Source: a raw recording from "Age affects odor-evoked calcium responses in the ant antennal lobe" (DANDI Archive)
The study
The authors image the antennal lobe of living clonal raider ants (Ooceraea biroi) to ask whether odour coding differs between young, nurse-like workers (about two weeks old) and older, forager-like workers (about two months old). Ants received five general odorants or two alarm pheromones, at 3% or 48% in paraffin oil, or the oil alone.

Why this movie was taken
It is one recording of many, not chosen for what it shows: a 61-day-old worker given 3% ethylpyrazine, a general odorant, triggered from 2.4 to 7.4 s. GCaMP6s in Orco-positive olfactory sensory neurons reports calcium in their axons in the glomeruli. Two-photon, right lobe; up is lateral, right is anterior. Top row: mean of 4 planes 25-70 µm deep; bottom: 4 planes 85-130 µm deep; other depths are missed. Left: fluorescence, with contrast set separately for each row. Right: dF/F against the first 3 volumes (dark grey none, brighter a rise, black a fall). 40 volumes, 1.21 s apart, 0-47.18 s; 0.385 µm per pixel. Planes were aligned in x and y only; depth shifts can cause flicker or lobe-wide mottling, and bleaching slow dimming.

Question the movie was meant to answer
Does calcium in the sensory axons change around the odour stimulus in this older ant, and if so where, when and for how long?

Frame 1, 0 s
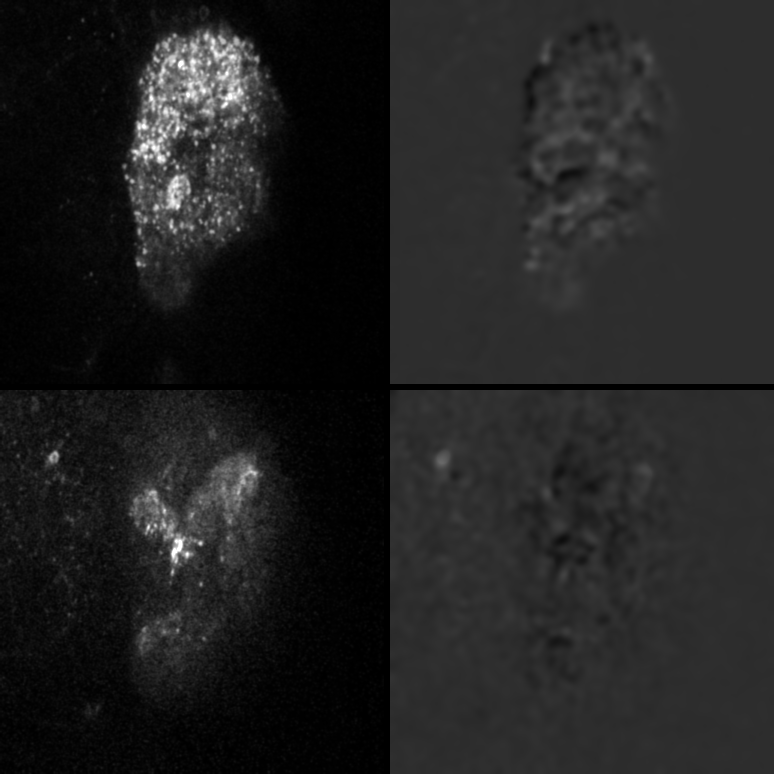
The sensory axons of this 61-day-old worker are at rest, before the odour arrives. Each olfactory neuron sits in the antenna and carries an odorant receptor paired with Orco, together forming a cation channel. In insects generally, neurons sharing a receptor converge on the same glomerulus, where they release transmitter onto projection neurons and local interneurons. When odour opens the channels, spikes reach the axon terminals and let calcium in, which GCaMP6s reports. The trial asks which glomeruli, if any, 3% ethylpyrazine recruits from 2.4 s, and how long their calcium stays raised.

In the shallower planes, labelled terminals pack the lobe as dense puncta, strongest laterally, with one compact bright patch toward the posterior side that is probably a single glomerulus or part of one. Deeper, the label separates into a posterior-lateral cluster, a longer anterior-lateral one and a dimmer medial one, around a bright central knot that may be converging axons. This resting brightness mixes indicator level, axon density and baseline calcium, so it does not rank activity.

Against baseline, the lobe shows only weak rises beside falls, with no whole glomerulus lit. As this volume is part of the baseline, that patchwork probably reflects small tissue shifts and noise rather than firing.

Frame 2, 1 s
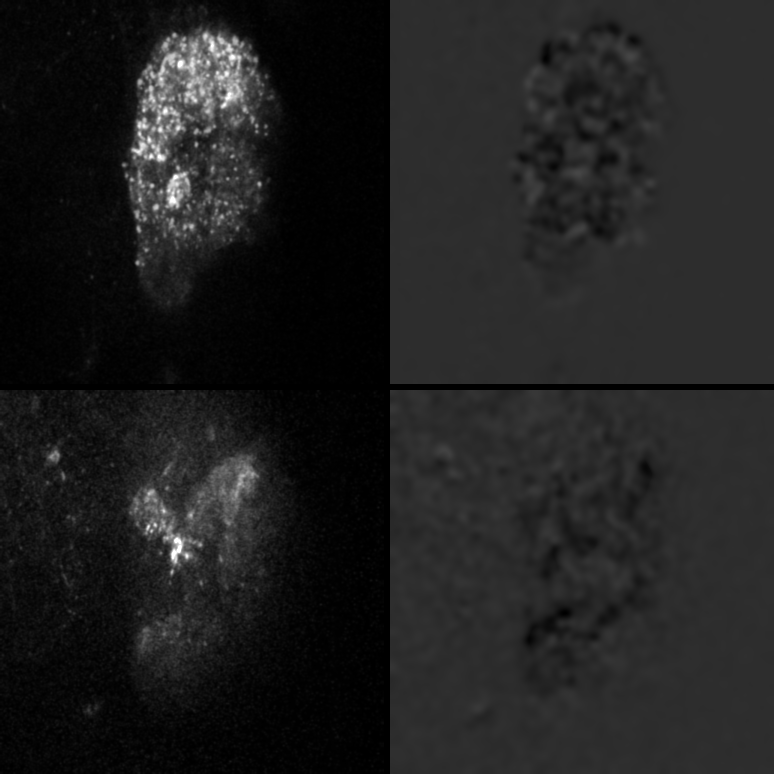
The sensory axons are still at rest, with about a second to go before the odour trigger, and no glomerulus has gained calcium. Across the middle and medial shallow lobe, the weak rises of the first volume have mostly given way to a fine mottle of small falls. Deeper, the falls now lie along the lateral edge of the medial cluster and at the tip of the anterior-lateral one.

A reversal within one volume that follows edges and puncta rather than filling a glomerulus fits slight movement of the tissue in depth better than a change in firing, and supports the earlier reading. Both volumes also contribute to the baseline, so a rise in one tends to be offset by falls in the others. Spontaneous firing, common in insect olfactory neurons, could add a little, but cannot be separated here. This flicker sets the bar: an odour response should exceed it, fill a glomerulus-sized area and persist.

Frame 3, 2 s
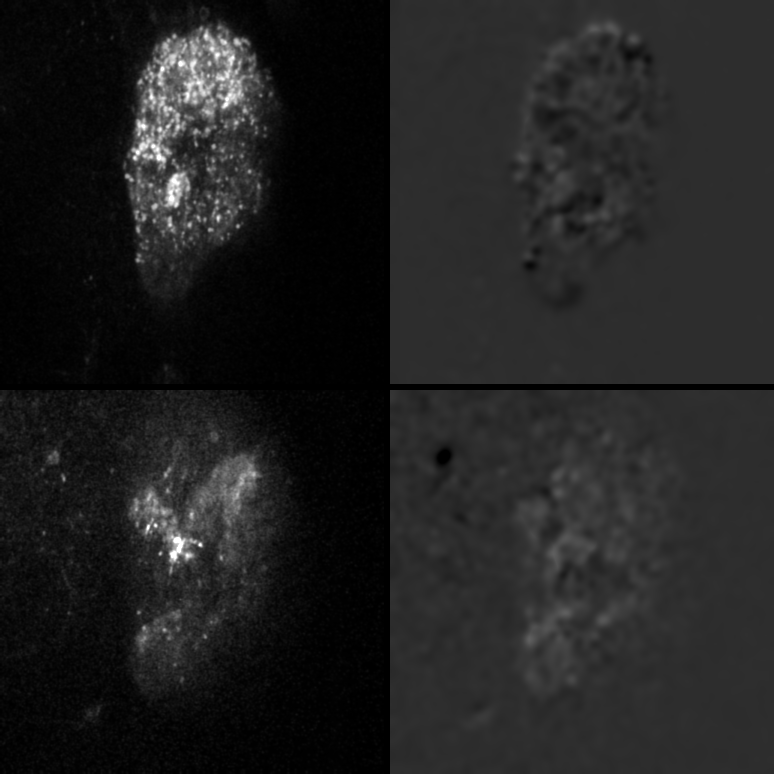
The sensory axons show no clear odour response as the trigger arrives. This volume begins at about 2.4 s, and odour must still reach the antenna before the neurons can fire and calcium can build up in their terminals.

Deeper, the lateral edge of the medial cluster has reversed from fall to weak rise, with similarly faint rises in the posterior-lateral cluster and beside the central knot. Sharp puncta like those of the shallower lobe now dot the medial cluster, while a small labelled spot posterior to the lobe drops strongly. Together these suggest that the tissue shifted slightly in depth, bringing different terminals into the sampled planes. The shallow lobe still mixes small rises and falls, and its compact posterior patch does not brighten as a unit.

A very early, broad calcium rise cannot be excluded. This is also the last baseline volume, so any response starting here would be partly subtracted from later ones.

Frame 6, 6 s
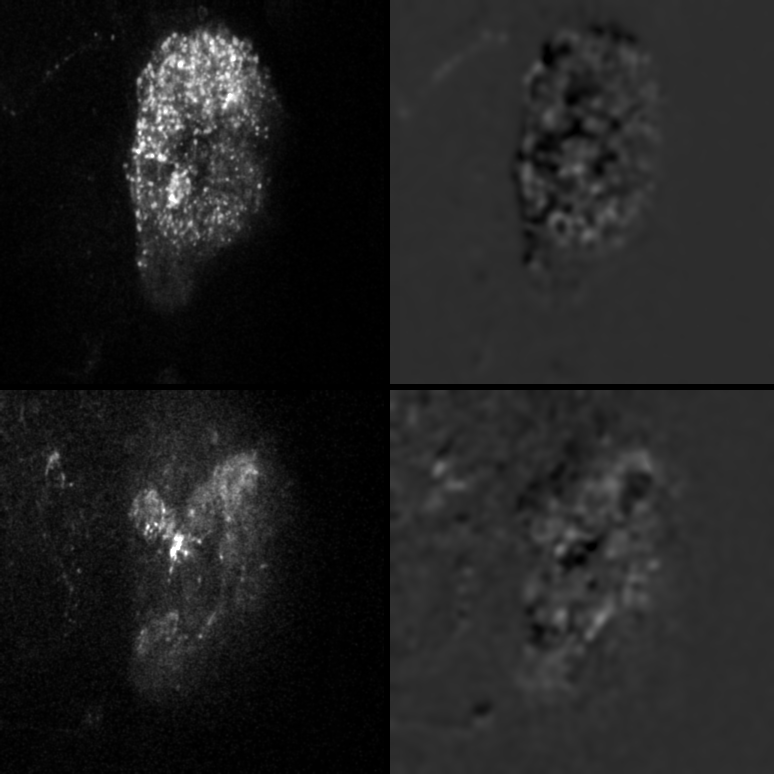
About 4 s after the odour trigger, the sensory axons still show no clear glomerular response. The main event is probably a shift of the brain in depth. The lobe changes little at first, then a coarse patchwork of rises and falls spreads through the shallow terminals and strengthens at both depths by 6 s.

Two things point to movement. A thin beaded process now appears outside the lobe, posterior-lateral in the shallow planes, and the small deep spot posterior to the lobe has become a hooked, branched strand. Inside the lobe, the central knot falls in part, while a narrow streak rises at the anterior edge of the medial cluster, as expected if different axons entered the sampled planes.

The ant may have moved its muscles or gut, perhaps prompted by the odour, but one trial cannot show that. Scattered rises in the medial shallow lobe could hide a weak calcium signal; only persistence in one glomerulus would support one.

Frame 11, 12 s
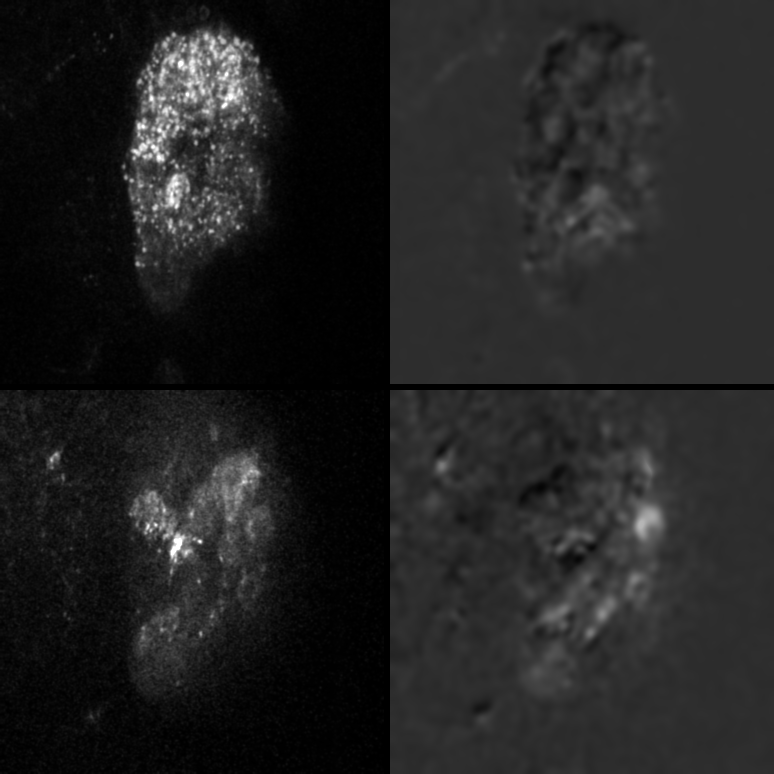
A compact group of terminals, about 10 µm across, gains calcium at the anterior edge of the deep lobe, most likely one glomerulus answering the odour. Its signal edges up at 7 s, jumps to about a third above baseline at 8 s, roughly 6 s after the trigger and just after its end, and approaches 60% by 12 s, while the tissue around it rises only 10-15%. A rounded outline with a bright core emerges there as the neighbouring strands keep their form, as expected if a dim glomerulus brightens in place.

Insect olfactory neurons can fire within milliseconds of odour contact (PMC6147046), so the late, gradual onset needs another cause, perhaps slow build-up of this odorant at the antenna. In a second ethylpyrazine trial of this ant the same site brightened with a similar delay; with propionic acid it did not, although another site did within 4 s of the trigger. That repeat argues against chance movement here.

The tissue does shift too. Streaks along the medial cluster and a diffuse medial rise appear with the changing anatomy, and the middle-to-medial shallow lobe holds a weak, broader rise from 10 s that is not separable from movement.

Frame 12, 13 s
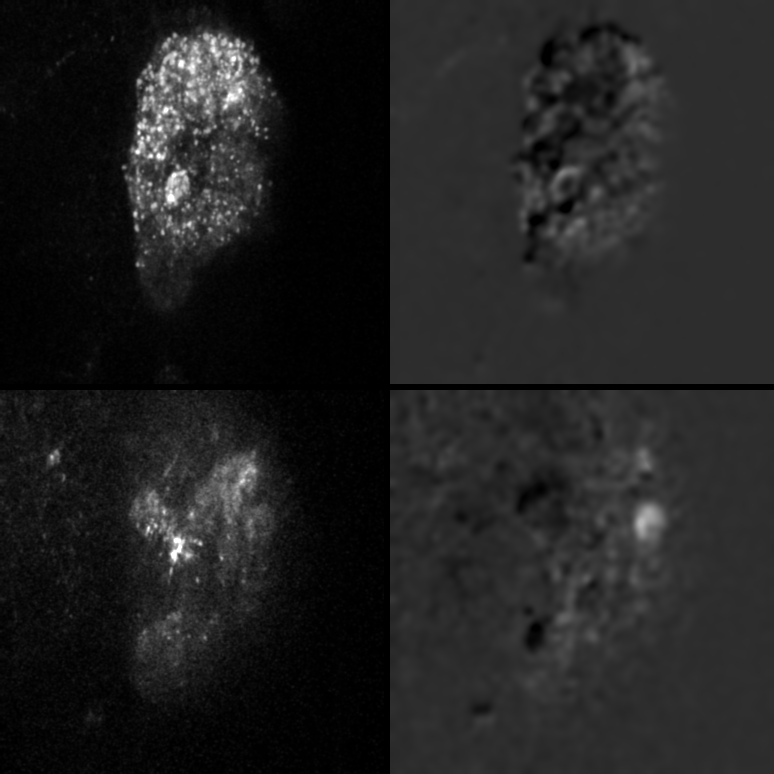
The glomerulus at the anterior edge of the deep lobe holds its raised calcium, now almost 6 s after the odour trigger ended, while the tissue around it shifts. Within one volume, the streaks along the anterior side of the medial cluster fade, the rise-and-fall pair at the central knot nearly vanishes, and a sharp fall opens at the medial cluster's lateral edge. The weak diffuse medial rise also fades. The deep axons as a whole now match their baseline arrangement better than at 12 s, so those vanished signals probably came mainly from movement.

In the shallow lobe, falls deepen posteriorly and laterally while weak rises spread anteriorly. This one-sided pattern fits a tilt or depth shift better than selective firing.

The anterior patch stays compact, in place and about 55% above baseline through this partial return. A signal brought in by displacement should have shrunk with the others, so its persistence favours calcium. Sustained firing, lingering odour or slow calcium clearance could each prolong the response.

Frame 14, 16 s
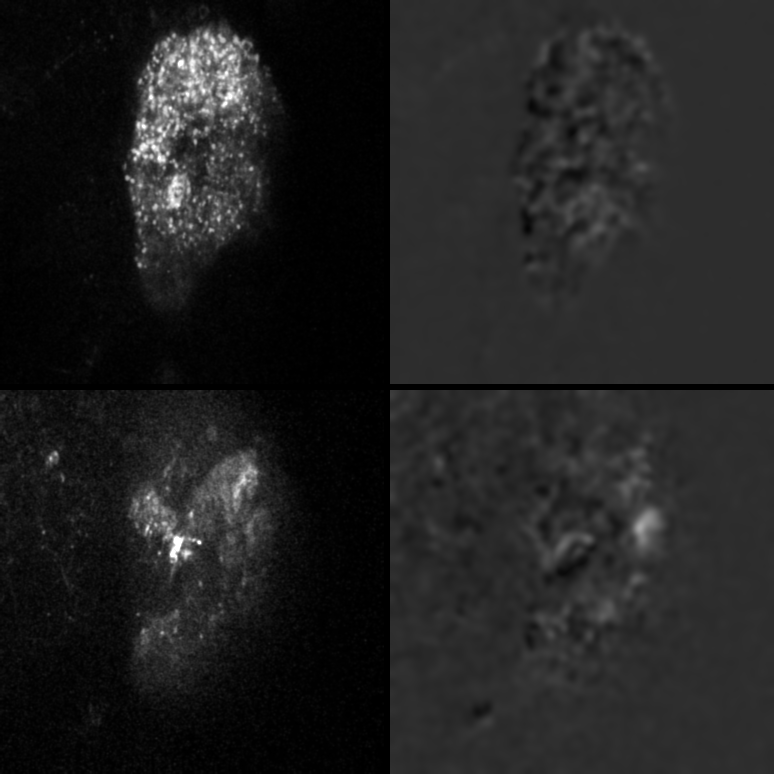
The glomerulus at the anterior edge of the deep lobe still holds raised calcium about 8 s after the odour trigger ended, with only a small dip. At 15 s the brain briefly settles close to its baseline position: the large falls in the shallow lobe shrink, the sharp fall beside the medial cluster fades, and the small spot posterior to the lobe almost loses its deficit. The anterior patch stays about 50% above baseline through this return while the tissue around it rises only 7%, which strongly supports calcium in a single glomerulus over a depth offset.

By 16 s the tissue has moved again, with a paired rise and fall at the central knot and a renewed fall at the posterior spot. The patch is slightly dimmer, but by no more than its volume-to-volume variation, so this is not clear evidence that calcium is clearing.

The middle-to-medial shallow terminals keep a weak, grainy rise through both volumes. It may be a faint second response, but its mottle is not yet separable from movement.

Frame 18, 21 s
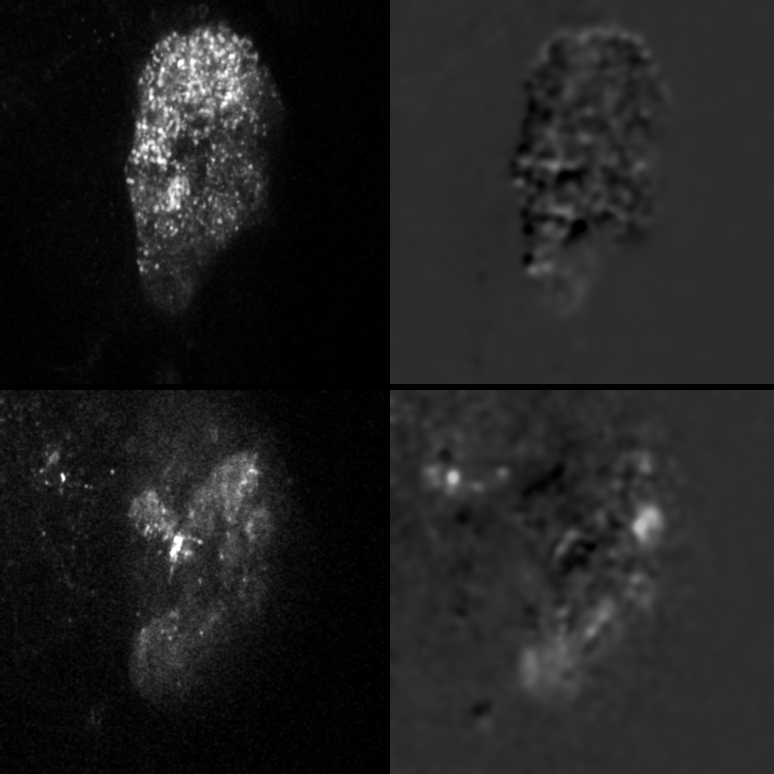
The glomerulus at the anterior edge of the deep lobe not only holds but slightly strengthens its calcium signal, to about 64% above baseline some 13 s after the odour trigger ended. The surrounding tissue stays within about 15%, so the contrast is the highest yet. GCaMP6s usually decays over a few seconds at most, so its slow kinetics alone would not explain this; sustained firing, lingering odour or slow calcium clearance could. In flies, some olfactory axon responses also remain raised more than 5 s after the odour ends (PMC5960692).

Around this patch, the tissue moves again. Falls come and go at the posterior-lateral cluster and central knot, then by 19 s bright spots enter view posterior-lateral to the lobe. From 19 to 21 s the medial cluster gains a diffuse rise and its anterior streaks return, as its rounded outline becomes clearer, which suggests different terminals in the planes.

The weak middle-to-medial shallow rise gives way to banded falls by 21 s, weakening the case for a second response. The anterior patch outlasts these changes and does not follow them, as expected of one activated glomerulus rather than displaced tissue.

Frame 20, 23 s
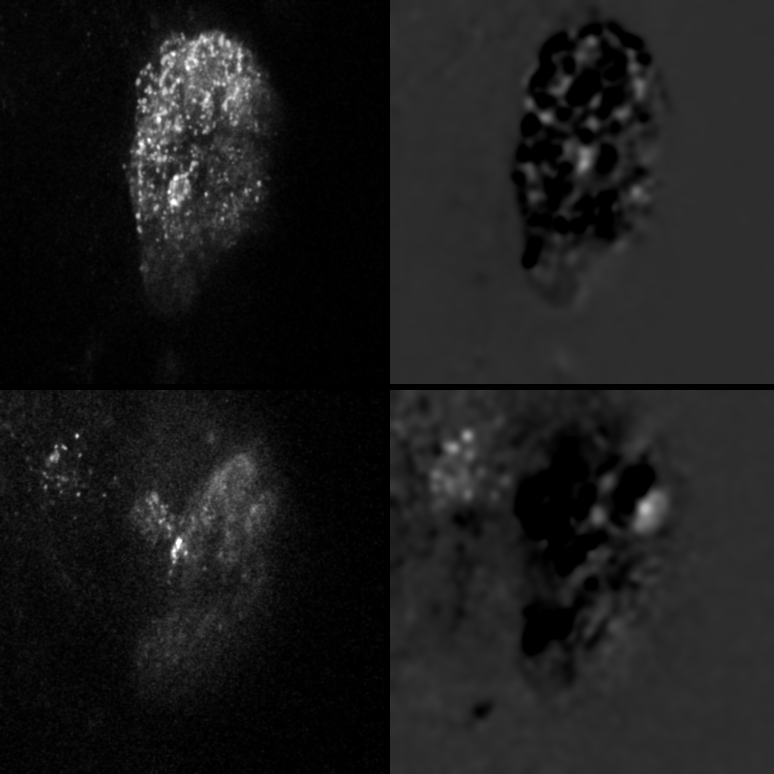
The brain makes its largest jump in depth so far between 22 and 23 s, so most of this change reflects which axons are sampled rather than what they are doing. Nearly the whole lobe falls within one volume, at both depths. The shallow puncta thin out and rearrange, the compact posterior patch becomes a small ring with a thin process, and outside the lobe one bright spot gives way to scattered puncta. Inhibition of the sensory terminals would lower calcium without redrawing anatomy, so these falls are not evidence for it.

At 22 s the medial cluster's diffuse rise had filled into a glomerulus-sized block, with stronger anterior streaks beside it. Both vanish at 23 s, too abruptly for GCaMP6s decay alone, so that rise was either movement or a signal now out of view.

The glomerulus at the anterior edge also loses part of its signal, from about 64% to 25% above baseline, and a strong fall borders it laterally as tissue leaves the planes. It still stands well above its surroundings, which fall below baseline, more than 15 s after the trigger ended. The drop is therefore probably displacement, not recovery of the response.

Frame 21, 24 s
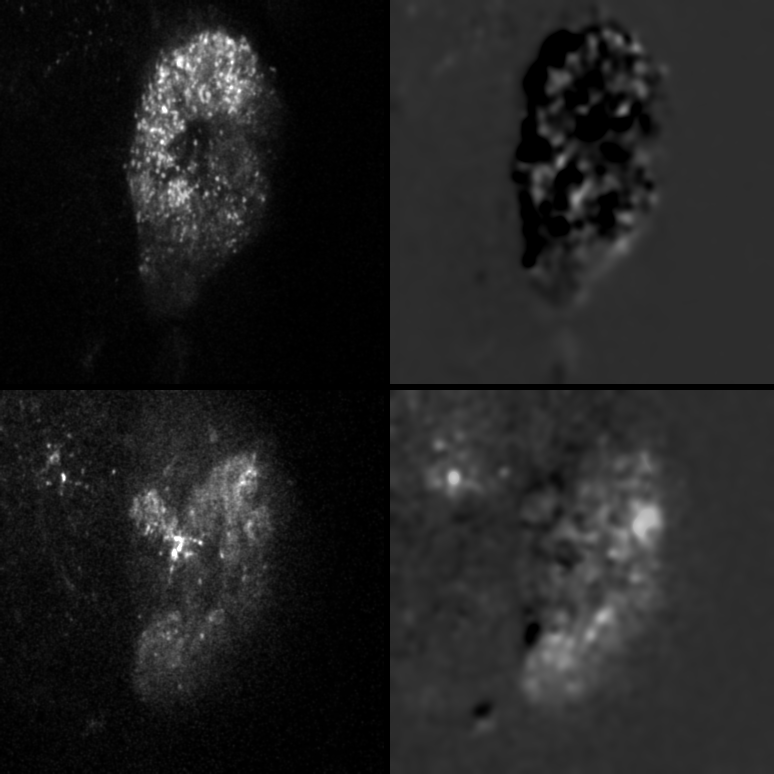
The deep axons swing partly back into view within one volume, while the shallow lobe moves still further from its baseline arrangement. The broad deep falls seen at 23 s nearly vanish, including in the posterior-lateral cluster, which supports reading them as movement rather than inhibition. The central knot is now a branched strand. Falls still cover most of the shallow lobe, strongest posteriorly and laterally, and its puncta are rearranged around a dark core where the compact posterior patch can no longer be picked out as an oval. The two depths do not recover together, so the tissue probably tilts or deforms rather than simply rising and falling.

The medial cluster's diffuse rise and anterior streaks return as its rounded outline reappears. A signal that comes and goes with anatomy probably depends mainly on which terminals are sampled, although calcium in a glomerulus moving in and out of view remains possible.

The glomerulus at the anterior edge recovers to nearly 80% above baseline, about 17 s after the trigger ended, and has lost its bordering fall. Its full return after the jump fits calcium that stayed high throughout. Weak rises now fill much of the deep lobe, around 25% beside the patch, so sampling adds something to its brightness here.

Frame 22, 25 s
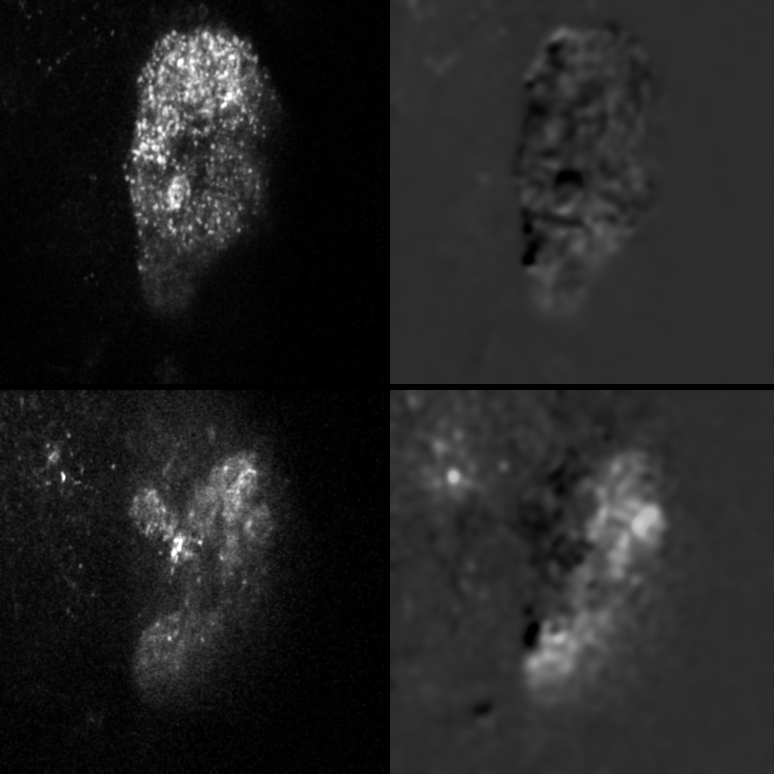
The brain settles back in depth, and the shallow axons return close to their baseline arrangement within one volume. The deep falls through the shallow puncta nearly all vanish, and the compact posterior patch reappears as an oval. So fast a recovery together with the anatomy confirms that those falls were displacement, not inhibition. Some offset remains: the oval patch carries a fall on its lateral side, and a small fall persists at the posterior-medial edge.

The deep axons have not fully returned. Bright spots remain posterior-lateral to the lobe, and the central region and the space beside it now fall. Meanwhile a diffuse rise spreads along the anterior-lateral cluster and the medial cluster, whose streaks blur into it. A spread this broad and late, about 18 s after the trigger ended, is more likely a lasting depth offset than newly recruited neurons.

The glomerulus at the anterior edge stays brightest, nearly 80% above baseline against about 30% in the tissue around it. Its borders merge with the wider rise in the change signal, but a rounded outline remains visible in the fluorescence, so the offset adds to its signal without accounting for it.

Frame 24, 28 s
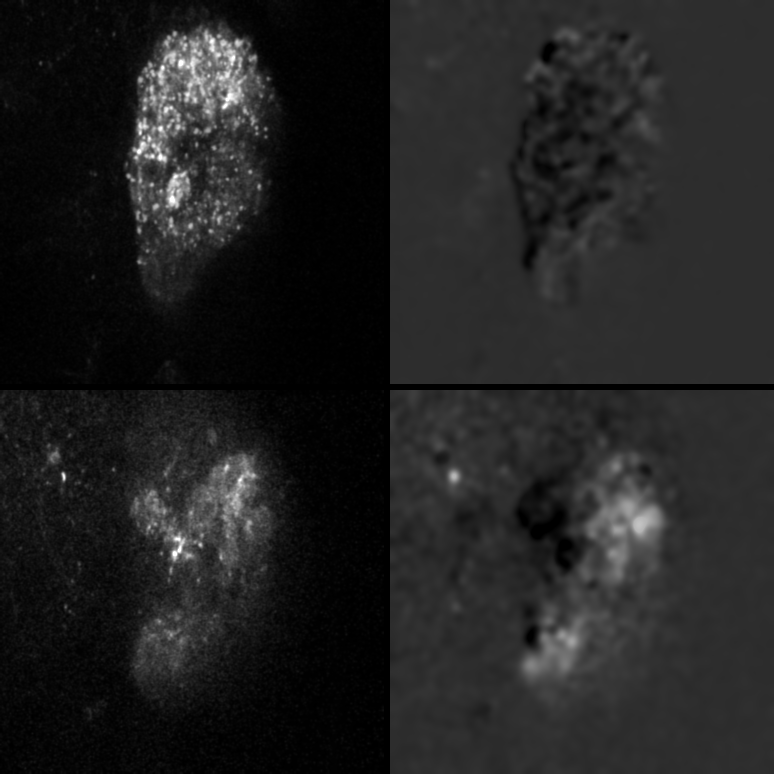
The brain shifts in depth again by 28 s, and the sensory axons show no new odour response. The posterior-lateral cluster, only patchily reduced at 25 and 27 s, falls almost as a unit within one volume, together with the central knot. A cluster-sized fall could mean less calcium, but its axons also look blurred, the shallow terminals fall in a fine mesh with weak rises along the anterior side, and the spot posterior to the lobe nearly recovers. Such joint changes fit displacement better than inhibition.

The wider deep rise now retreats: the band joining the anterior-lateral and medial clusters fades, leaving two separate areas. Its loss alongside this movement supports the view that it was largely a depth offset.

The glomerulus at the anterior edge remains brightest about 20 s after the trigger ended, only slightly dimmer at just over 70% above baseline, while the band beside it loses nearly half its signal. One volume of slight dimming during movement cannot be read as calcium clearance.

